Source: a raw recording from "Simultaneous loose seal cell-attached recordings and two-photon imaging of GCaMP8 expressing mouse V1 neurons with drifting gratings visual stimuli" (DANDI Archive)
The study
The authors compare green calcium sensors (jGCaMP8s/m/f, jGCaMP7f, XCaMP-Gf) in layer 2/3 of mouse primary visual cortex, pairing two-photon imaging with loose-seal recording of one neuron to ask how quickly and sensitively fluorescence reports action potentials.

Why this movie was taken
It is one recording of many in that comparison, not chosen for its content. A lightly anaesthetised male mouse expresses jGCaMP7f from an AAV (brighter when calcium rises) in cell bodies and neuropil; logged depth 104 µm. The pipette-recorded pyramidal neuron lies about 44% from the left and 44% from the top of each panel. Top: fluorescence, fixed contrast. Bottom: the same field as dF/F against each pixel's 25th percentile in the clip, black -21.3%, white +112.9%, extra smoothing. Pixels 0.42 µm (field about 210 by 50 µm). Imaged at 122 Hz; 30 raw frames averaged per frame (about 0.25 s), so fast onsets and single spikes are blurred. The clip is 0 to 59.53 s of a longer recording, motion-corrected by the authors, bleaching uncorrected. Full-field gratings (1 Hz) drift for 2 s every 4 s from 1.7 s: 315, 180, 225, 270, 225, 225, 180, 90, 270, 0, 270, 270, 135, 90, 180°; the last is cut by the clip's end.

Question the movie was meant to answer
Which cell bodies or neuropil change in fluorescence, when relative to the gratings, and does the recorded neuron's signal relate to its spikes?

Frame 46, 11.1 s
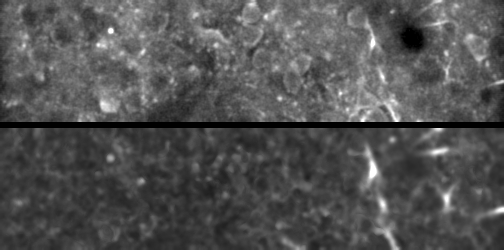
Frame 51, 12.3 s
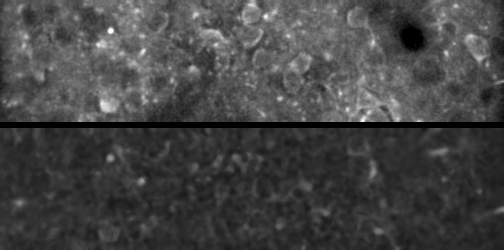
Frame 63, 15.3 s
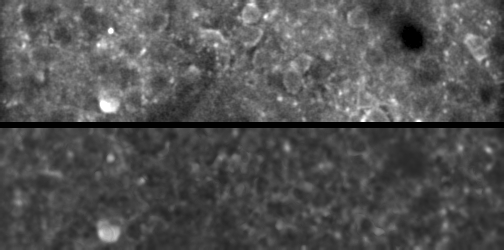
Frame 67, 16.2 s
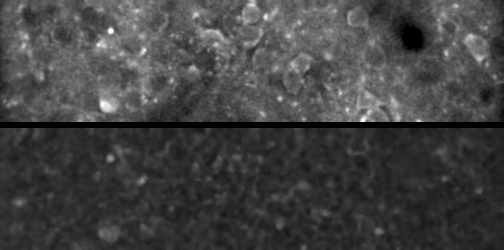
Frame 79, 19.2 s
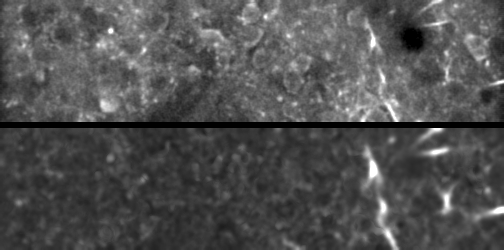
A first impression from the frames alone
Scattered, unevenly thick processes respond together and only to 225°. Seen: pieces on both sides of the vessel light up strongly in all three 225° trials and not at 315°, 180° or 270° before the tissue moved, while nearby somata stay dim. The left strand has a spindle-shaped swelling and further thick points along it. Established: back-propagating or dendritic spikes can fill a dendritic arbor with calcium, and smooth interneuron dendrites are often beaded. Inference: this may be one out-of-plane neuron, either an apical arbor of a deeper pyramidal cell or a beaded interneuron. Sharp selectivity would be notable for many mouse interneuron types. The decay within about a second makes glia less likely.

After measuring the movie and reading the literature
Scattered pieces behave as one motion-selective dendritic tree
Nine scattered pieces of nerve-cell branch near a blood vessel lit up together, with matching timing, in all three presentations of one motion direction and in none of six cleanly testable presentations of other directions, as expected if they are dendrites of a single neuron.

What could not be tested comes first. There is no z-stack to trace the pieces, no 45° or usable 0° trial, and no 122 Hz data. One-cell identity and cell type are therefore inferred, and direction cannot be separated from orientation selectivity.

The first reader's observation stands. Thin processes around a vessel, faint or invisible at rest, brightened during all three 225° gratings. Nine pieces were defined from the first trial alone; 9/9, 9/9 and 8/9 exceeded 0.2 dF/F in the three trials. The consensus peaked at 0.75, 0.83 and 0.53. In six cleanly in-plane trials of 315°, 180° (two), 270°, 135° and 90° it never exceeded 0.017. Three further trials, with the plane partly shifted, also failed; three were in the wrong plane. After 46 s the texture around the pieces again matched the start at 0.96-0.97, so the late negatives count.

Do the pieces belong together? Latency varied between trials, near 1.35, 1.45 and 0.6 s at half-rise, and every piece followed that sequence. After removing average responses, eight pieces still correlated at 0.89-0.99. Of eight other responsive patches more than 5 µm away, seven gave -0.34 to 0.42, although small patches are noisy. One, near (355,107), gave 0.84: more arbor, or a synchronous neighbour. A single neuron is the best reading, at about 88%.

Measurements against: one piece rose 0.25 in a 270° trial as the plane returned, and one 0.17 in a 90° trial. Relative gains vary by up to a quarter. Right-field similarity dipped in the 225° trials, but also in trials without strand signals, while the left field stayed at 0.94-0.98.

Selectivity and large transients favour a pyramidal apical arbor. Uneven thickness, measured on one strand, looks like undulation through a thin focal plane: brightness changes fivefold while width hardly does. A sharply tuned interneuron is possible, but nothing measured favours it. Averaging to 0.25 s could hide small asynchronies but not create the direction-specific pattern.

None of five other movies, all from other animals, shows the full pattern; three contain selective processes. In passages read, the source paper analyses V1 cell bodies. The nearest opened paper, PMC6974354, reports branches of traced layer 5 tufts in V1 correlating at 0.92 with rare branch-specific events. What is left as new is one more inferred example. The rest of this recording, at 122 Hz with 45° and later 225° trials, would test selectivity; a z-stack would test identity.

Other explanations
1. One interneuron with uneven dendrites (about 15-20%). For: uneven brightness; synapsin promoter labels interneurons. Against: 0 responses in the clean 180° and 270° trials, 45° away; the paper says interneurons give smaller responses and less sharp tuning. Not excluded.
2. Several similarly tuned neurons (about 10%). For: one patch 11-12 um away (353-355,107-110) shares the timing at 0.84-0.90 and need not belong to the same arbor. Against: 0.89-0.99 after removing the average response, versus -0.34 to 0.42 in seven of eight other responsive patches more than 5 um away. Tightly synchronous or electrically coupled cells remain possible at 0.25 s.
3. Focus or motion artefact (<3%). For: right-field similarity dips in 225° trials. Against: left field 0.94-0.98; similar or larger dips in 315° and late 180° trials without strand signals; the large plane shift does not produce the strands.
4. Glia or vessel processes (<3%). For: near a vessel. Against: neuronal promoter, rapid decay, repeatable selectivity.
5. The recorded neuron's dendrites (<1%): it logged no spikes in the three 225° trials and many at times when the pieces were dark.
6. Branch-specific local spikes: not seen; 26 of 27 piece-by-trial responses exceed 0.2. Small events are not excluded.

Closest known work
Nearest: PMC6974354 (opened by passages), single layer 5 neurons in mouse V1, 120 Hz single-plane apical tuft imaging; branches of one neuron correlate at r=0.92 (25 fields, 14 neurons, 6 animals), branch-specific events are rare, and orientation selectivity does not alter the correlation. Same: separate in-plane branches respond together, including to gratings. Differs: traced cells, awake mice, GCaMP6; here one inferred cell, lightly anaesthetised, jGCaMP7f. Left as new: only this additional example.
PMC10192216 (opened by passages): segmentation permits discontinuous dendritic pieces as one ROI and suggests merging above 0.8; different stimuli, layer 1.
PMC6879601 (opened by passages): L2/3 V1 orientation tuning survives apical tuft ablation; not about coactive pieces.
PMC12121936 (abstract): grouping subcellular ROIs of one neuron.
PMC9640570 (abstract), PMC6428725 (abstract): hippocampal interneuron dendrites. Three searches found no match for sharply direction-tuned interneuron dendrites in mouse V1; that is not proof of absence.

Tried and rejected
Branch-specific events: none found, one component carries 96% of variance. Focus artefact: rejected on the left field and on the similar dips in non-responding trials, though right-field dips exist. Common tuning alone: first tested with one spot, then with 15 other responsive patches. Loss of the plane after 46 s: rejected, texture around the pieces is 0.96-0.97. Common origin from piece axes: no single convergence point, so no soma located. Left swelling as a soma: unlikely, its core is about 2 um at half height. Automatic elongated-object counts across movies were not used, because the detector also flags motion and neuropil.
Processing: the clip is 60 s of a 160 s recording, averaged 30 frames to 0.25 s, smoothed, 8-bit with gamma (undone). Averaging could hide asynchrony below 0.25 s and inflate apparent simultaneity, but cannot make direction-specific structures or matching trial latencies of 0.6 versus 1.4 s. Single-plane sectioning can break one continuous dendrite into pieces and create uneven thickness. Excerpting limits the 225° trials to three and removes 45°; the selectivity could weaken in the rest.

